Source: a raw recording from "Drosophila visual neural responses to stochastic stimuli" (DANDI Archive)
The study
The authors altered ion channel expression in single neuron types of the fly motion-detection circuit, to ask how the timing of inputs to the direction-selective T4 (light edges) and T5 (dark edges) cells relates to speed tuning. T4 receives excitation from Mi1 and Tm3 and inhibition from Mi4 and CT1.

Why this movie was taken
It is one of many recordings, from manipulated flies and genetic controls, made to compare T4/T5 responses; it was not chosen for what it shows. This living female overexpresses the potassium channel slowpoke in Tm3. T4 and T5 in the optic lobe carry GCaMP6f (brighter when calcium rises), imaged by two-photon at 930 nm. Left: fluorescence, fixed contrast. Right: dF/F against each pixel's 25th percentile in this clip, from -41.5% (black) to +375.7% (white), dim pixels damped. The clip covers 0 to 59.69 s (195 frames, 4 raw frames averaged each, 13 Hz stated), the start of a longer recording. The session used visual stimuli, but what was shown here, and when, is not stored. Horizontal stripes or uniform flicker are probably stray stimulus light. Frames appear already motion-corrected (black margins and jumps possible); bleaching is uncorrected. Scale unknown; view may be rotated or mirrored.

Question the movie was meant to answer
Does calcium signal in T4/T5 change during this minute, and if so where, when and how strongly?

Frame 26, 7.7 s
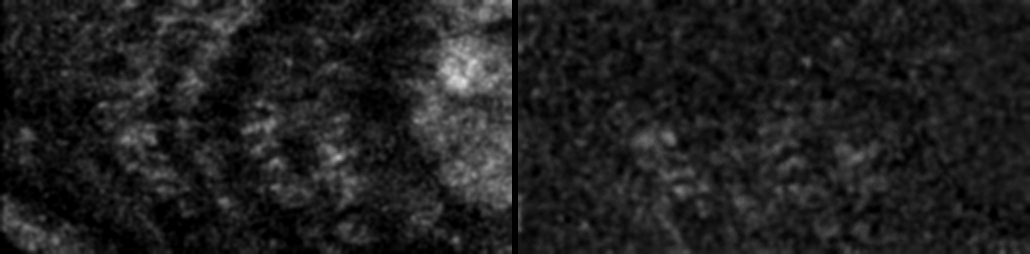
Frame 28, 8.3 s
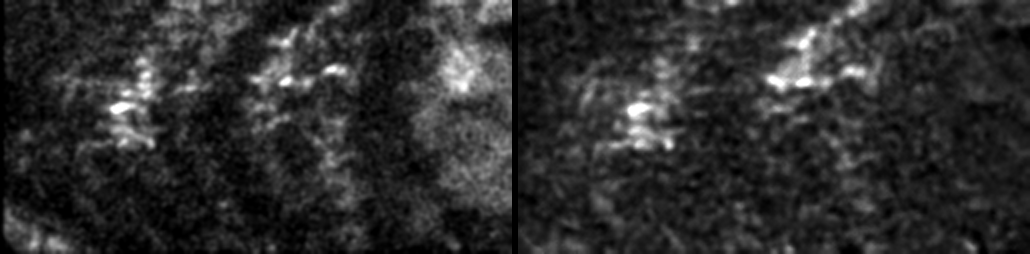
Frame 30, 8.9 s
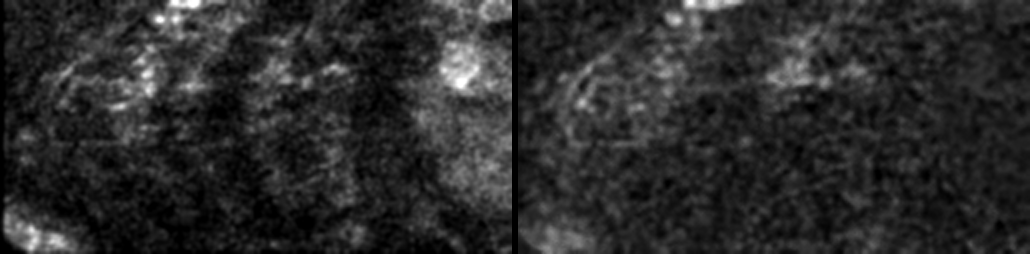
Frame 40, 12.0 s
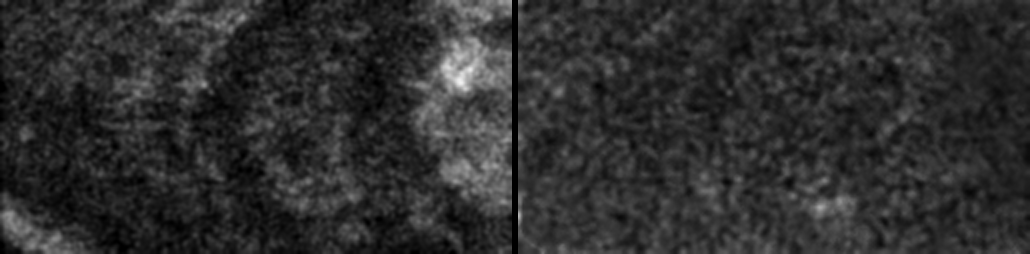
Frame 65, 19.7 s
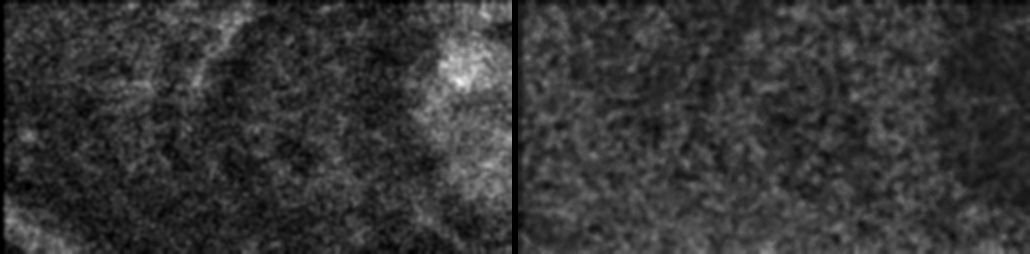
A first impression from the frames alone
Flanking fibres and possible somata respond only when the glow is brightening. Seen: in all three brightening periods (8.6-8.9, 33.5-34.5, 57.5-58.2 s) the curved fibres and the lower-edge cluster rise after the arbors. During the strong darkening response at 22.2 s, which fills the adjacent far-side arbors and nears the top of the dF/F scale, neither rises visibly; nor do they at 49.2 s. Established: T4 responds to light edges and T5 to dark edges. Inference: the neurites and somata in this plane may belong mainly to T4, or light-edge responses may load distal compartments with more calcium. Either would separate T4 from T5 in a recording where one indicator labels both.

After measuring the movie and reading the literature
Light-only strip is probably the T4 dendrite layer
In three of the four flies where it was measured, a strip of tissue lit up when the screen brightened but hardly when it darkened; it is more likely the layer where light-edge (T4) cells receive input than a cluster of cell bodies, which makes the result ordinary.

The identity of the structure cannot be settled in these recordings, and one fly goes against the pattern: in rec_15982290 a similar strip is visible but silent in both phases, in a movie with much motion. The reading below holds for three of four flies measured.

T4 and T5 are the fly's light-edge and dark-edge motion detectors, here carrying one calcium indicator. The first reader saw a cluster at the tissue edge and curved fibres respond only while the glow, probably screen light, brightened.

The cluster does behave so. In the main movie it rises by 198 and 340 units in two brightenings and by 28 and 9 in two darkenings; in the first darkening the neighbouring arbors are as strong as in the first brightening (667 and 672). A trace of up to 18% remains in darkening. The second darkening was weak everywhere and tests little. The contrast repeats in rec_15982218 and in a control fly without manipulation, where arbors respond equally to both phases. Altogether the strip responds in 6 of 6 brightenings and, at most faintly, in 6 darkenings. Slowpoke in Tm3 is not needed, and stray light does not explain it.

The fibre claim is too wide. Three of five traced fibres in the main movie follow it; two horizontal ones also respond in darkening, as does a long fibre in rec_15982218.

The cell-body label is probably wrong. In the control fly the structure is an even sheet along which activity sweeps in order, in opposite directions in the two brightenings, as expected of a map of visual space. In the main movie the sweep is ordered but does not reverse, and in rec_15982218 it is loose. There, a fibre from the sheet to the arbors fires with it, and the dark-phase fibre runs apart, although the sheet-linked fibre also has a smaller dark-phase rise. Published anatomy puts T4 dendrites in medulla layer 10 and the cell bodies of T4 and T5 together in the lobula plate cortex; in rec_15982290 round bodies lie beyond the bands, away from the strip. A sheet answering to light alone fits T4 dendrites, and dark-phase fibres fit T5. This is inference; a T4-only line would test it.

The delay behind the arbors is one to four frames and varies along the strip, so it needs no slow spread of calcium.

The reader's first inference, that these parts belong mainly to T4, is supported for the strip; distal loading is not. T4's preference for light edges is textbook. The source paper could not be opened. The finding is ordinary.

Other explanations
T4 somata at the lower edge (0.10). For: would also be light-only; lumpy strip in the main movie; silent strip in one fly is no problem. Against: even sheet and ordered sweep in the control; round bodies lie beyond the bands in rec_15982290; somata of T4 and T5 share one cortex, so a mixed cluster should include dark responses.
Light-edge responses load distal compartments with more calcium in all cells (0.03). Against: 2 of 5 traced fibres in the main movie and one in rec_15982218 respond strongly in darkening. Not tested in identified single cells.
Stray light, focus or motion (0.02). Against: peaks fall back while glow stays high, survive three backgrounds and removal of displaced frames. Focus has no independent marker.
Sampling of visual space or of cells in the plane (0.03). With two darkenings per movie, the part of the map seen by the strip may have been missed. It is plausible for the main movie's darkening 2; less so for the control, where both darkenings drive arbors fully.

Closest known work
Nearest: PMC7069908 (opened, passages), a review reporting Maisak et al. 2013: T4 responds to moving ON edges with little or no OFF response, T5 the reverse; T4 links M10, and T5 the lobula, to the lobula plate. Same: polarity split. Differs: separate driver lines. Left as new: nothing in principle, only the view of both in one mixed-label plane.
PMC6797552 (opened, passages): EM of the second chiasm; T4 and T5 somata in lobula plate cortex, T4 neurites in bundles to M10, T5 in sheets to Lo1. Differs: no activity.
PMC5582866 (opened, passages): T4/T5 imaging in four lobula-plate layers with ON and OFF edges. Differs: no strip or fibres in the passages read.
PMC13211874 (opened, passages): GCaMP6f in T4/T5 terminals, ON/OFF stimuli. Differs: about C2/C3.
PMC9474608: source, could not be opened.

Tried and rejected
Stray light: three backgrounds. Motion: registration (shifts up to 1.2 px in the main movie), displaced frames removed. Somata: close-up, kymograph, seed map. 'All fibres light-only': rejected. A fixed delay from arbor to distal parts: not supported. A general reversal of the sweep: withdrawn, since the main movie does not show it. My first draft said the other three movies lacked the view; rec_15982290 does show a strip and went against the pattern. Edge loss makes false dips in the strip near 10 and 58.5 s, and in rec_15982218 after about 48 s, so its third brightening is unusable and its darkening 2 partly compromised. The broad fibre boxes of a check mix fibres and were replaced by traced lines in a check.
Could processing produce it? Four raw frames are averaged, so delays under 0.3 s cannot be judged. The dF/F panel was not used. Fixed contrast limits may clip bright arbors and compress ratios; I did not measure clipping. None of these depends on glow direction. The excerpt is 780 of 12762 raw frames, so only two darkenings were available per movie.

